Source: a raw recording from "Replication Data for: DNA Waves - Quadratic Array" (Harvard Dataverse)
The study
Cell-free polymer physics. Solutions of purified, stained DNA are driven by pressure through a microfluidic channel holding a square array of fixed micropillars (pitch about 18 µm). DNA length, concentration, buffer and pressure vary between recordings. There are no cells or enzymes.

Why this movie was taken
It is one of a pressure series with phage lambda DNA (48.5 kbp), 100 ng/µL in 5x TE with beta-mercaptoethanol (inferred 3%); here the nominal pressure is 222 mbar. When pressure was switched on or off is unknown. Single-panel widefield fluorescence, 10x, mid-array (inferred from the file name). Grey is DNA-bound dye (YOYO-1 per the paper); brightness roughly follows local DNA amount and illumination. Pillars and walls are dark. Single molecules are not resolved. 225 consecutive raw frames, 21.0 ms apart (exposure 19 ms), cover 27.62 to 32.33 s of a 60 s recording. About 1.60 µm per pixel (inferred), field about 819 µm. Flow direction along the channel is not recorded, and fluid can pass several pillars between frames. Contrast is fixed within this movie (gamma 0.8), so brightness cannot be compared with other movies. The recording was not chosen for what it shows and may be uneventful.

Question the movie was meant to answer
At this pressure, how is DNA fluorescence distributed among the pillars, and does that distribution change over time?

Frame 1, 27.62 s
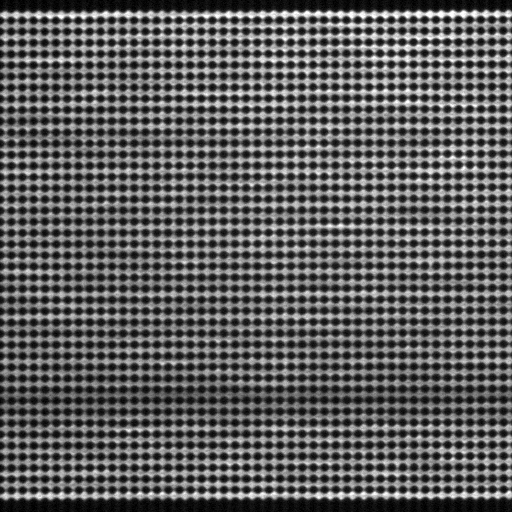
The system is a crowded solution of stained lambda DNA being pushed through a fixed square lattice of pillars. Each molecule is a flexible coil that, fully stretched, would span about one pillar pitch. At 100 ng/µL, known coil sizes predict that neighbouring coils overlap, so the solution should behave as an elastic fluid. Molecules are sheared beside pillars, stretched where flow splits and converges, and recoil if they have time to relax. In other work, such elastic stresses can destabilise flow even with negligible inertia, concentrating polymer into strands or waves. This recording asks whether 222 mbar produces such uneven distribution, and whether it persists.

In this frame, DNA occupies the whole array, but unevenly. The open lanes parallel to the channel walls carry most signal, while the narrow gaps between successive pillars are dimmer, partly perhaps from pillar blur. Within lanes, DNA forms thin, bright streaks extending past several pillars, and a broader DNA-poor band runs lengthwise nearer one wall. No regular transverse or oblique wave is evident. This lengthwise texture suggests DNA is being drawn out along the flow, though motion during the 19 ms exposure would also lengthen concentrated patches. One frame cannot establish speed, direction or steadiness.

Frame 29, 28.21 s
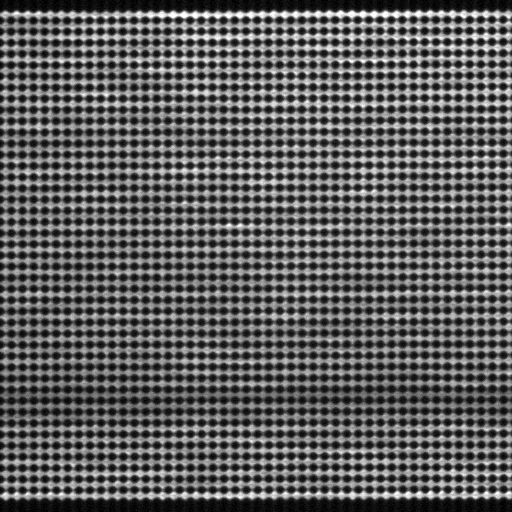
The DNA solution is flowing steadily along the lanes, and individual DNA-rich patches turn over quickly while the broad distribution holds. Where a bright patch can be matched between moments, it moves left to right along its own lane at roughly 1.5 to 1.8 mm/s. At that speed the DNA in view is replaced in about half a second, so the similar streak in the same mid-channel lane now is probably new material.

Exposure blur would then span only one or two pillars. Streaks several pillars long, each longer than one stretched lambda molecule, are therefore probably real, elongated many-molecule concentrations. DNA would pass a pillar about every 12 ms, well below the roughly 0.1 s relaxation known for dilute lambda coils and further below the 1.43 s used in related pillar-array work (PMC10893274), leaving little time to recoil.

The DNA-poor band near one wall persists through this turnover. Illumination is unlikely to be its main cause: recordings at higher pressures share the same lengthwise brightness gradient but have their dimmest lanes elsewhere. The band is therefore probably dilute fluid fed continuously from upstream. No organised wave appears.

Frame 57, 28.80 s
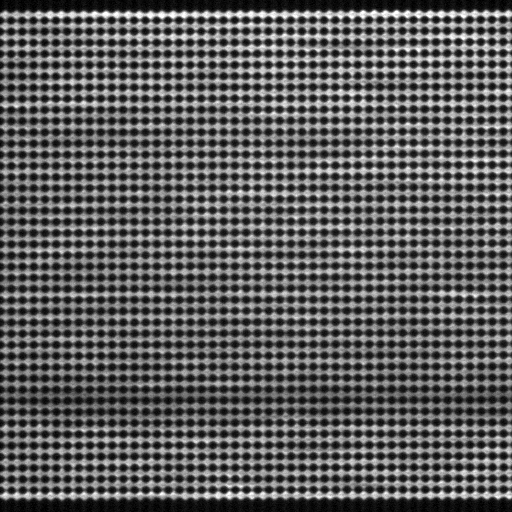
The DNA solution keeps flowing lengthwise without reorganising: local streaks are replaced, while the broad distribution barely changes. Two bright streaks can be provisionally matched over about 0.1 s. Each moves left to right by roughly eight pillars, supporting the earlier 1.5 mm/s estimate, and each stays in its own lane. This suggests mostly parallel flow with little exchange across pillar rows over that distance.

Dilute lambda DNA is known to diffuse at about 0.5 µm²/s, so a molecule would wander less than 1 µm sideways while crossing the view. Diffusion therefore cannot erase the streaks here. They may be uneven DNA concentration inherited from upstream and drawn out by shear, rather than patterns made locally by elastic stress; these frames cannot separate the two.

The DNA-poor lanes near one wall outlast the turnover, but their darkest stretches shift. Real depletion therefore probably contributes alongside any fixed illumination effect. Still no regular wave forms.

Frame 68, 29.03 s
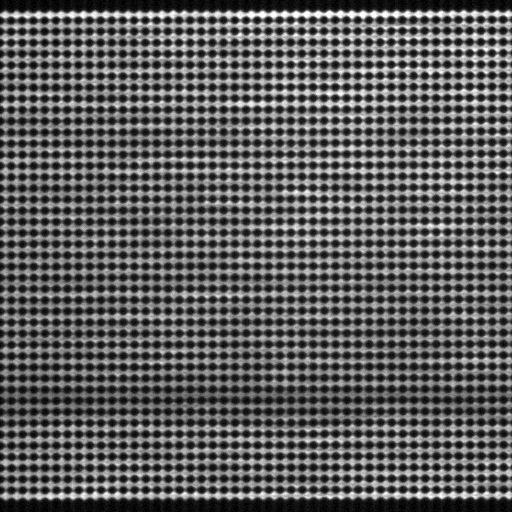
The DNA solution is still carrying its unevenness downstream, lane by lane. A bright streak about four pillars long in the half away from the DNA-poor band moves left to right by about five pillars in 0.06 s, staying in its lane. Another, in the wall lane beside the DNA-poor band, travels about 13 pillars in 0.15 s, or 1.6 mm/s. Flow along this wall is therefore no slower than inside the array. That is plausible because the dense pillars supply most of the drag, leaving the wall only a narrow zone of slowed fluid. Patches within the DNA-poor band itself are slower, at about 1.3 mm/s, so the band differs from its surroundings in speed as well as in DNA.

A faint DNA-poor patch several rows wide also appears upstream of mid-channel and drifts downstream. Because it spans lanes, it could be a weak multi-lane concentration fluctuation, perhaps from elastic stresses, or uneven DNA supplied from upstream. It is diffuse and does not repeat, so it is not yet a wave. The DNA-poor band near the wall persists.

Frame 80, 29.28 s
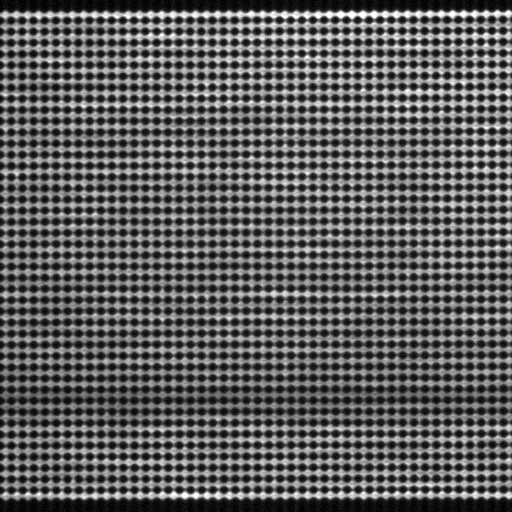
The DNA solution kept flowing steadily, carrying its unevenness downstream without building any new order. A short DNA-rich streak in the half away from the DNA-poor band moves about seven pillars in 0.08 s within one lane, or roughly 1.6 mm/s, consistent with earlier estimates.

The faint multi-lane DNA-poor patch, only about 5% below the local average, can be provisionally followed from the upstream part of the view to well past mid-channel at about 1.4 mm/s, close to the 1.6 mm/s of streaks in the same lanes. It is therefore probably dilute fluid travelling with the flow, rather than a disturbance running through it. That favours uneven DNA supplied from upstream, though a weak elastic fluctuation formed earlier and then carried along would look similar. The patch stays diffuse, with no clear sharpening or regular successors, so elastic stresses are not visibly amplifying it over this distance.

The DNA-poor band near the wall remains although roughly half the DNA in view has been replaced, again pointing to continuous feeding from upstream.

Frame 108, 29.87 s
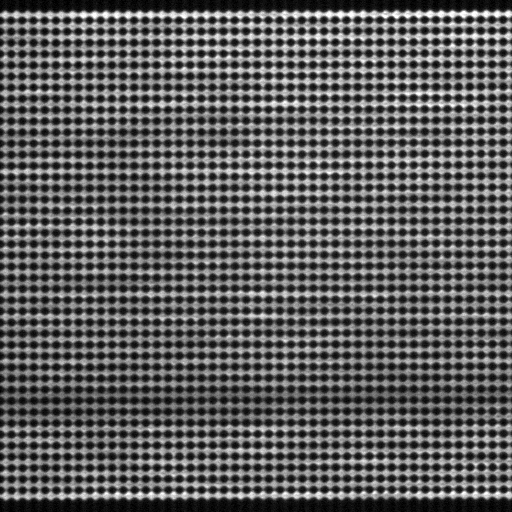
The DNA solution was fully replaced in view over this interval, yet its overall distribution stayed the same, so the flow still looks statistically steady. The DNA-poor band holds the same few lanes after more than two seconds, about four replacements, so a chance dilute parcel is ruled out and steady upstream feeding is the likelier source. In related pillar arrays, stripes along the flow at low flow speeds were attributed to sample concentration fluctuations and viscoelastic focusing in the inlet channels (PMC10893274), which could act here too.

DNA-rich stretches in the wall lane beside that band move left to right at about 1.7 mm/s, at least as fast as the 1.5 to 1.7 mm/s of most interior lanes, so wall drag does not visibly slow this lane. The slowest fluid lies inside the DNA-poor band, at about 1.4 mm/s. Dilute solution is less viscous and should run faster under the same drive, so those lanes probably meet extra resistance, perhaps a partial blockage.

Another faint, multi-lane DNA-poor patch now lies upstream of mid-channel, much as one did about 0.8 s ago. Dilute parcels therefore seem to recur, through uneven supply or weak elastic fluctuations. Two diffuse patches do not establish a rhythm, and there is still no sharp wavefront.

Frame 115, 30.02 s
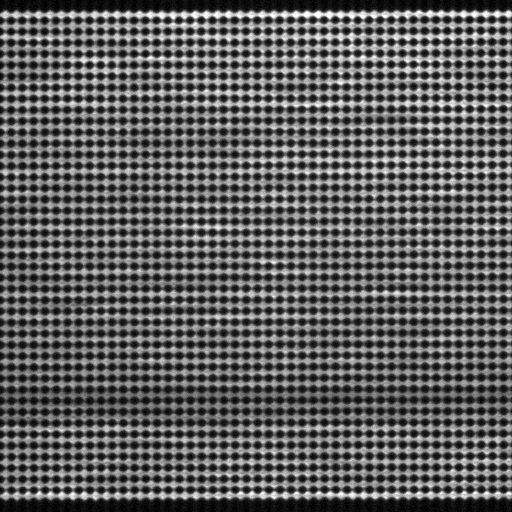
The DNA solution keeps carrying its unevenness through the array without visibly remodelling it. One compact DNA-rich streak can be provisionally matched from mid-channel to about twelve pillars downstream over 0.15 s, or roughly 1.5 mm/s, and it stays in its lane. Late in the interval, a short DNA-poor stretch in another lane, in the half away from the persistent band, advances about four pillars in 0.04 s. Rich and poor parcels therefore travel at similar speeds within matching error, as expected if both are concentration differences carried by the fluid.

The rich streak does not lengthen clearly despite passing so many pillars. Its DNA probably lies near the lane centre, where speed varies least; if so, most of its drawing-out happened upstream.

The latest diffuse multi-lane patch is too faint to follow reliably, so it adds no evidence for a recurring rhythm. The DNA-poor band persists, with no wavefront.

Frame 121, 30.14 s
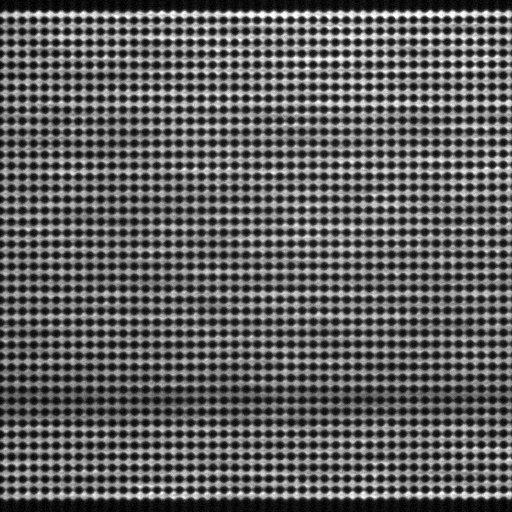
The DNA solution keeps flowing lengthwise, and about a quarter of the DNA in view is replaced without any change in the overall distribution. In the half away from the DNA-poor band, a rich stretch in one lane near the wall advances roughly two pillars per 21 ms, or about 1.7 mm/s. That agrees with earlier estimates within matching error.

A new rich streak enters another lane already concentrated, then moves about four pillars in 0.06 s. Its arrival shows that at least some unevenness forms upstream of this view, although elastic stresses could have produced it there.

The bright streak seen mid-channel at the start becomes hard to pick out at its expected downstream position. If the match is right, its DNA is probably being spread along the flow by faster lane-centre and slower pillar-side fluid, since diffusion alone is too slow; movement out of focus could look the same. The DNA-poor band persists, and no wavefront appears.

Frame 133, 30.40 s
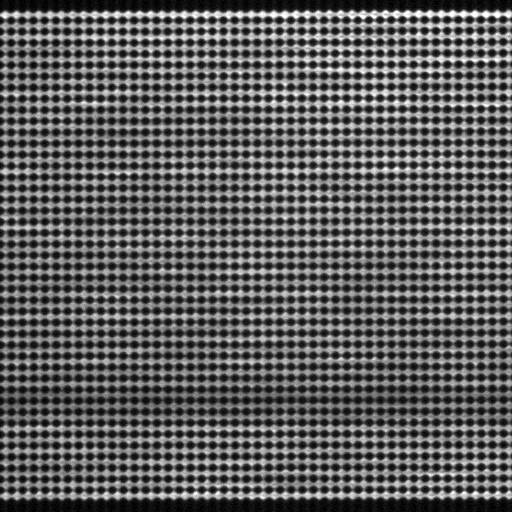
The DNA solution keeps flowing lengthwise, and by the earlier speed estimate about half the DNA in view is replaced while the broad distribution stays put. Several compact streaks, each a few pillars long, now lie in separate lanes of the upstream half. At that speed their DNA was still outside the view at the start, so they probably arrived already concentrated, supporting an upstream origin for much of the unevenness. They are scattered rather than aligned across lanes, so they do not form a wavefront.

One streak in the half away from the DNA-poor band seems to advance four to five pillars in about 0.04 s, somewhat faster than before, but lookalike neighbours make this too uncertain to mean acceleration.

That half also stays brighter downstream as its DNA turns over. Recordings at other pressures show the same lengthwise gradient, about 8%, so it reflects illumination rather than retained DNA. The DNA-poor band persists; because its lanes are not the dimmest at higher pressures, it is mostly a real shortage of DNA.

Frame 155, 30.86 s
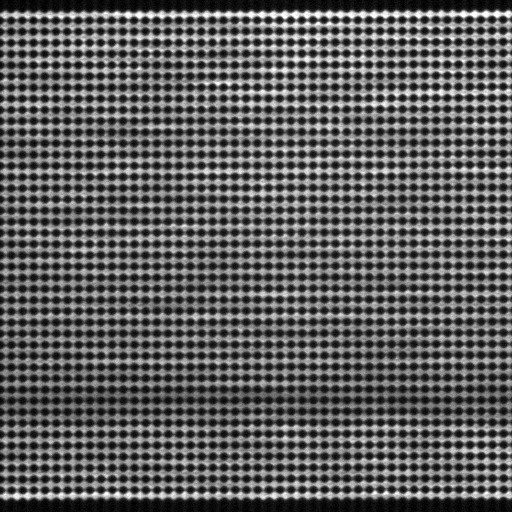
The DNA solution keeps flowing steadily, and by the earlier speed estimate most of the DNA in view is replaced while the broad distribution stays the same. One rich streak near the wall farther from the DNA-poor band can be provisionally matched over about 0.06 s; it moves roughly five pillars downstream in its lane, or about 1.4 mm/s, so there is no sign of speeding up or slowing down.

A few lanes between that wall and mid-channel stay about a tenth richer than their neighbours in the downstream half, although their bright patches shift, and they have done so since the start. Broad illumination would not single out one lane. A wider gap between its pillars is also unlikely to be the main reason, because at higher pressures the same lanes differ from their neighbours by much less. These lanes are therefore probably fed richer fluid from upstream, and weak mixing across pillar rows lets the difference survive.

Elsewhere, compact streaks come and go in unaligned lanes. The DNA-poor band persists beyond three seconds, and no transverse wave appears.

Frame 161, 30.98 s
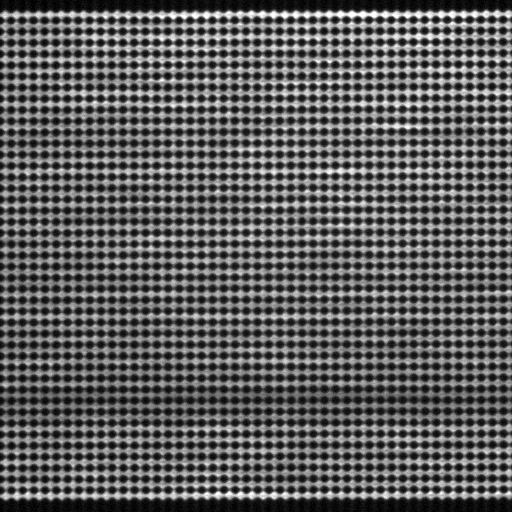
The DNA solution keeps flowing steadily; by the earlier speed estimate about a quarter of the DNA in view is replaced while the broad distribution holds. One rich streak, in the half away from the DNA-poor band, can be followed for nearly the whole interval. Its rear advances about seven to eight pillars and its front nine to ten, so the streak appears to lengthen from about four pillars to six. The ends of a patch are faint and hard to place, but this is the clearest sign so far of a parcel being drawn out within the view.

Faster DNA at the lane centre probably outruns DNA slowed beside the pillars, spreading the parcel along its lane. Uneven coil stretching could contribute, but coils are not resolved. Two other streaks keep to their lanes at roughly 1.5 mm/s. The DNA-poor band persists, and there is no wavefront.

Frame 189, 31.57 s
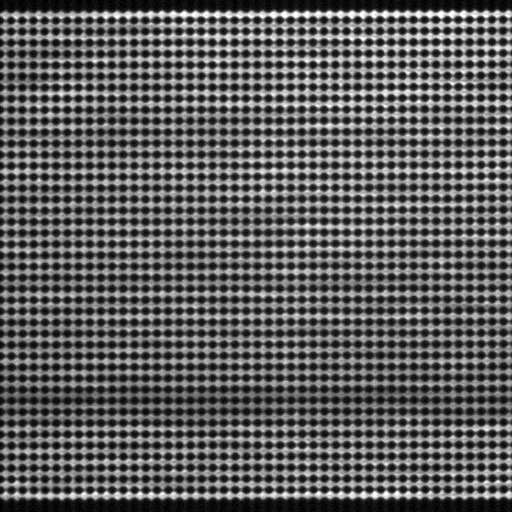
The DNA solution keeps flowing steadily, and by the earlier speed estimate all the DNA in view is replaced at least once while the broad distribution holds. Early in the interval, a rich streak in the half away from the DNA-poor band can be provisionally matched over about 0.1 s. It advances roughly eight pillars in its lane, or 1.4 mm/s, without clearly lengthening. Averaged over all lanes, however, rich and poor stretches do spread along the flow, from about four pillars to about seven in 0.1 s. Drawing-out is therefore the usual fate of a parcel here, probably because lane-centre DNA outruns pillar-side DNA, and a streak that stays compact is the exception.

After this streak should have left the view, that lane carries another, and a mid-channel lane also holds a streak both at the start and now. Upstream fluid may be feeding some lanes repeatedly, but with so many streaks the coincidence could be chance.

A DNA-poor patch about seven lanes wide and roughly 10% below the local average has entered upstream near the wall farther from the persistent band. It shows no sharp edge, and no organised wave appears.

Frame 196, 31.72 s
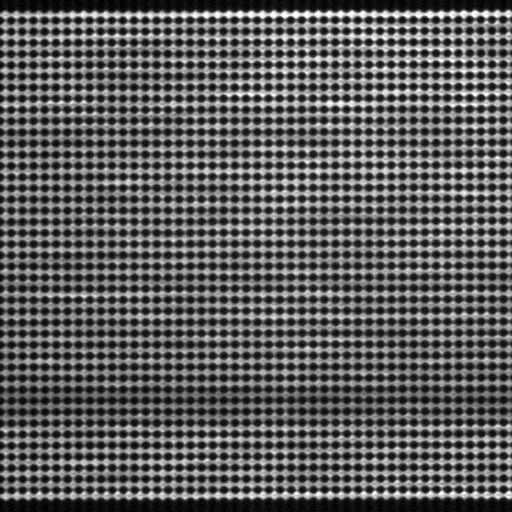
The DNA solution keeps flowing steadily, and by the earlier speed estimate about a quarter of the DNA in view is replaced without a change in the broad distribution. The DNA-poor patch that entered near the wall farther from the persistent band can be followed about ten pillars downstream, or roughly 1.2 mm/s. It spans about seven lanes and lies 10 to 12% below the local average, well outside the usual multi-lane variation of about 2.5%. Single-lane streaks in the same lanes move faster, at about 1.7 mm/s. The broad patch probably includes slower fluid beside the pillars, although a weak elastic fluctuation that lags the flow would look similar. It has blunt edges and no successors, so it is not a wave.

In the same half, two compact rich streaks in adjacent lanes advance at very roughly 1.5 to 2 mm/s. The higher value could reflect DNA concentrated near the fast lane centre; indistinct ends make it no evidence of acceleration. The streaks lie at different distances downstream, without a shared front.

Several further streaks now occupy upstream lanes where this interval's incoming DNA should be, again suggesting uneven supply. The DNA-poor band persists.

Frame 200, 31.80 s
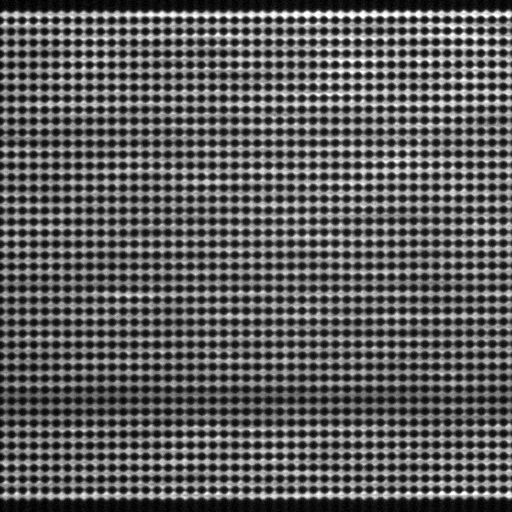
The DNA solution keeps flowing lengthwise, with about a sixth of the DNA in view replaced and the broad distribution unchanged. Two rich streaks far apart across the channel, one in the half away from the DNA-poor band and one just past the centreline toward it, each advance at roughly 1.3 to 1.5 mm/s without leaving their lanes. A third streak between them covers seven to eight pillars. Such differences are partly real, because speed varies across the channel: patches move at about 1.7 to 1.8 mm/s in the lanes just inside the wall farther from the band, 1.5 mm/s near mid-channel, 1.3 to 1.4 mm/s inside the DNA-poor band, and 1.6 to 1.8 mm/s between the band and its nearer wall. DNA-poor lanes are thus also slow lanes, which suggests that extra resistance there accompanies the poor DNA supply.

Several neighbouring lanes near the wall farther from the DNA-poor band now carry rich streaks at roughly similar distances downstream, with the dilute patch behind them. This is a loose multi-lane grouping, carried along with the fluid. Uneven supply or a weak elastic fluctuation formed upstream could produce it, but its ragged edges do not make a wavefront. The DNA-poor band persists.

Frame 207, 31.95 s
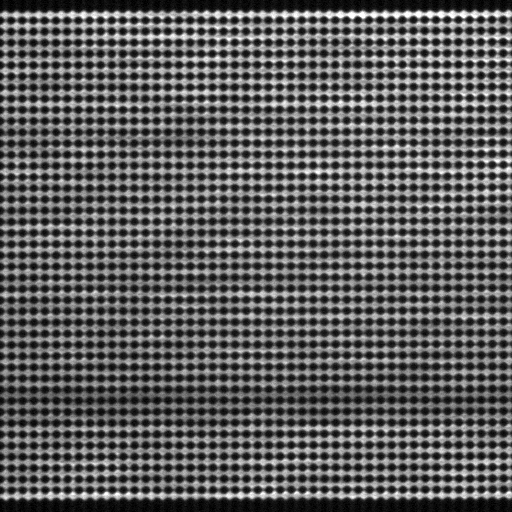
The dilute patch near the wall farther from the persistent band deepens as it passes mid-view, the clearest change in this interval. Averaged over its core lanes it falls from about 12% below the local average to about 15% near 31.9 s, then begins to recover. Some of its lanes become more dilute while lanes at its margins refill, so lanes moving at different speeds may simply be bringing their dilute stretches into line; weak elastic focusing is an alternative. It remains one isolated patch with no sharp front or regular partner, so it is not a wave.

Elsewhere the solution keeps flowing, with about a quarter of the DNA in view replaced. A rich streak near that wall advances about eleven pillars in 0.13 s, or 1.6 mm/s, and seems to lengthen from about four pillars to six, as lane-centre DNA outruns DNA beside the pillars. Between that wall and mid-channel, rich streaks in a few neighbouring lanes travel as a loose, ragged group at roughly 1.2 to 1.5 mm/s, carried with the fluid rather than sharpening.

Another diffuse DNA-poor patch lies upstream of mid-channel across several lanes, and the persistent DNA-poor band holds its place.

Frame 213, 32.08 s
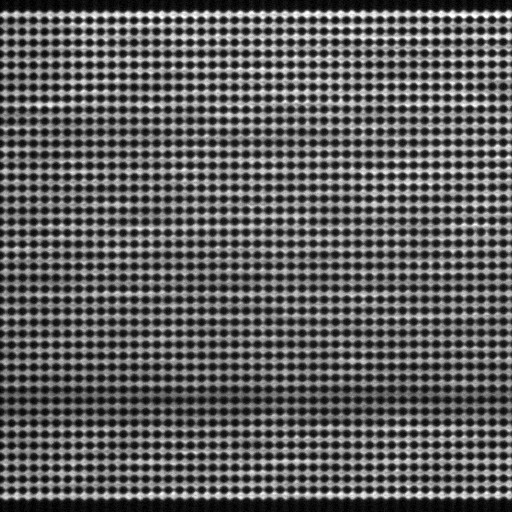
The DNA solution keeps flowing steadily, with about a quarter of the DNA in view replaced and the broad distribution unchanged. In the half away from the persistent DNA-poor band, a compact rich streak moves about five pillars downstream in 0.06 s, or 1.4 mm/s, keeping its length of about four pillars within error. Nearer the wall, the large dilute patch breaks up as it moves downstream: its core recovers from about 15% below the local average to about 7%, leaving a small DNA-poor pocket beside a pillar row that travels at about the streak's speed. The pocket stays recognisable while passing several pillars, so mixing between neighbouring lanes is probably weak; the wider patch is more likely dispersed by lanes and layers moving at different speeds than erased by diffusion.

The second diffuse DNA-poor patch in this half appears to reach mid-channel, fainter but without a sharp edge. Another rich streak follows in the same lane as the first, and new streaks occupy upstream lanes. Both fit uneven supply from upstream, though elastic stresses could have created the unevenness there. The DNA-poor band persists, and no transverse wave forms.

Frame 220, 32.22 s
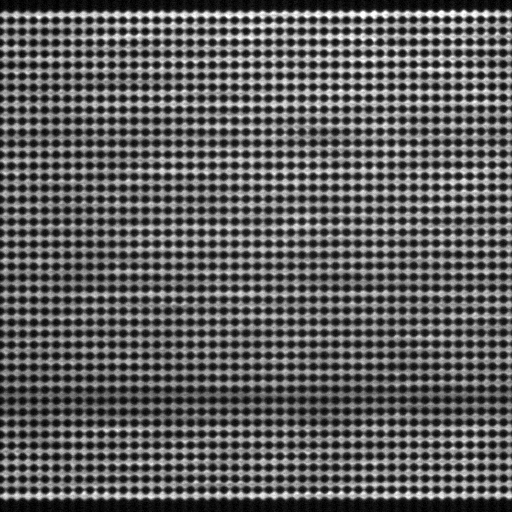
The DNA solution keeps flowing steadily, with about a quarter of the DNA in view replaced and no change in the broad distribution. Near mid-channel, a rich streak already well downstream advances roughly two pillars in 21 ms and leaves the view within 0.04 s, still in its lane. Further upstream in that lane, another rich stretch may move about thirteen pillars over the whole interval, or 1.6 mm/s, but its long, patchy shape makes the match tentative.

Diffuse DNA-poor fluid now occupies several lanes upstream near mid-channel, where newly arrived fluid should be. It adds to the evidence that dilute parcels recur, without showing a regular rhythm or whether uneven supply or elastic stress made them. New rich streaks also lie upstream near both walls, unaligned with one another.

The DNA-poor band has lasted about 4.6 s, nearly the whole clip. At this pressure, the clip shows changing parcels carried through a stable overall distribution, with no organised wave.

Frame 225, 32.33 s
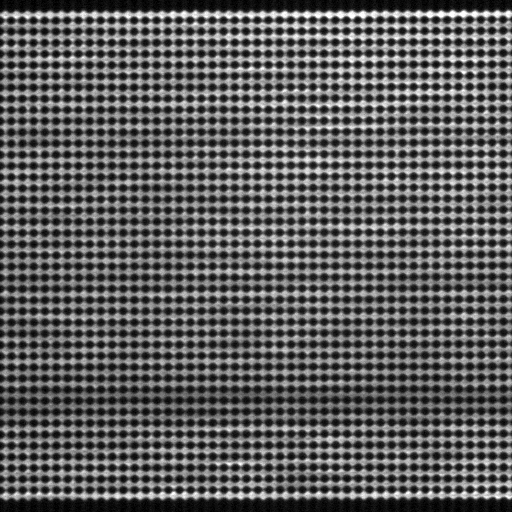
The DNA solution keeps flowing steadily to the end of the clip. By the earlier speed estimate, about a fifth of the DNA in view is replaced and the broad distribution holds. Between the DNA-poor band and its nearer wall, a rich streak can be provisionally followed about nine pillars in 0.105 s, or 1.5 mm/s, within its lane.

In the opposite half, rich streaks in several neighbouring lanes travel past mid-channel together. Two advance roughly three to four pillars in 0.042 s, but their ends are staggered, and diffuse DNA-poor fluid follows upstream. This resembles the earlier loose groupings, so multi-lane rich and poor parcels probably recur. Uneven supply or elastic stresses upstream could produce them; neither a sharp front nor a regular rhythm appears.

Over these 4.7 s, then, individual parcels change within tens of milliseconds while the lane-wise pattern lasts. The DNA-poor band persists at about two thirds of the brightness of the lanes beside it, and its fluid is also slower than elsewhere. Because the dimmest lanes lie elsewhere at higher pressures, steady dilute feeding explains it better than fixed illumination.

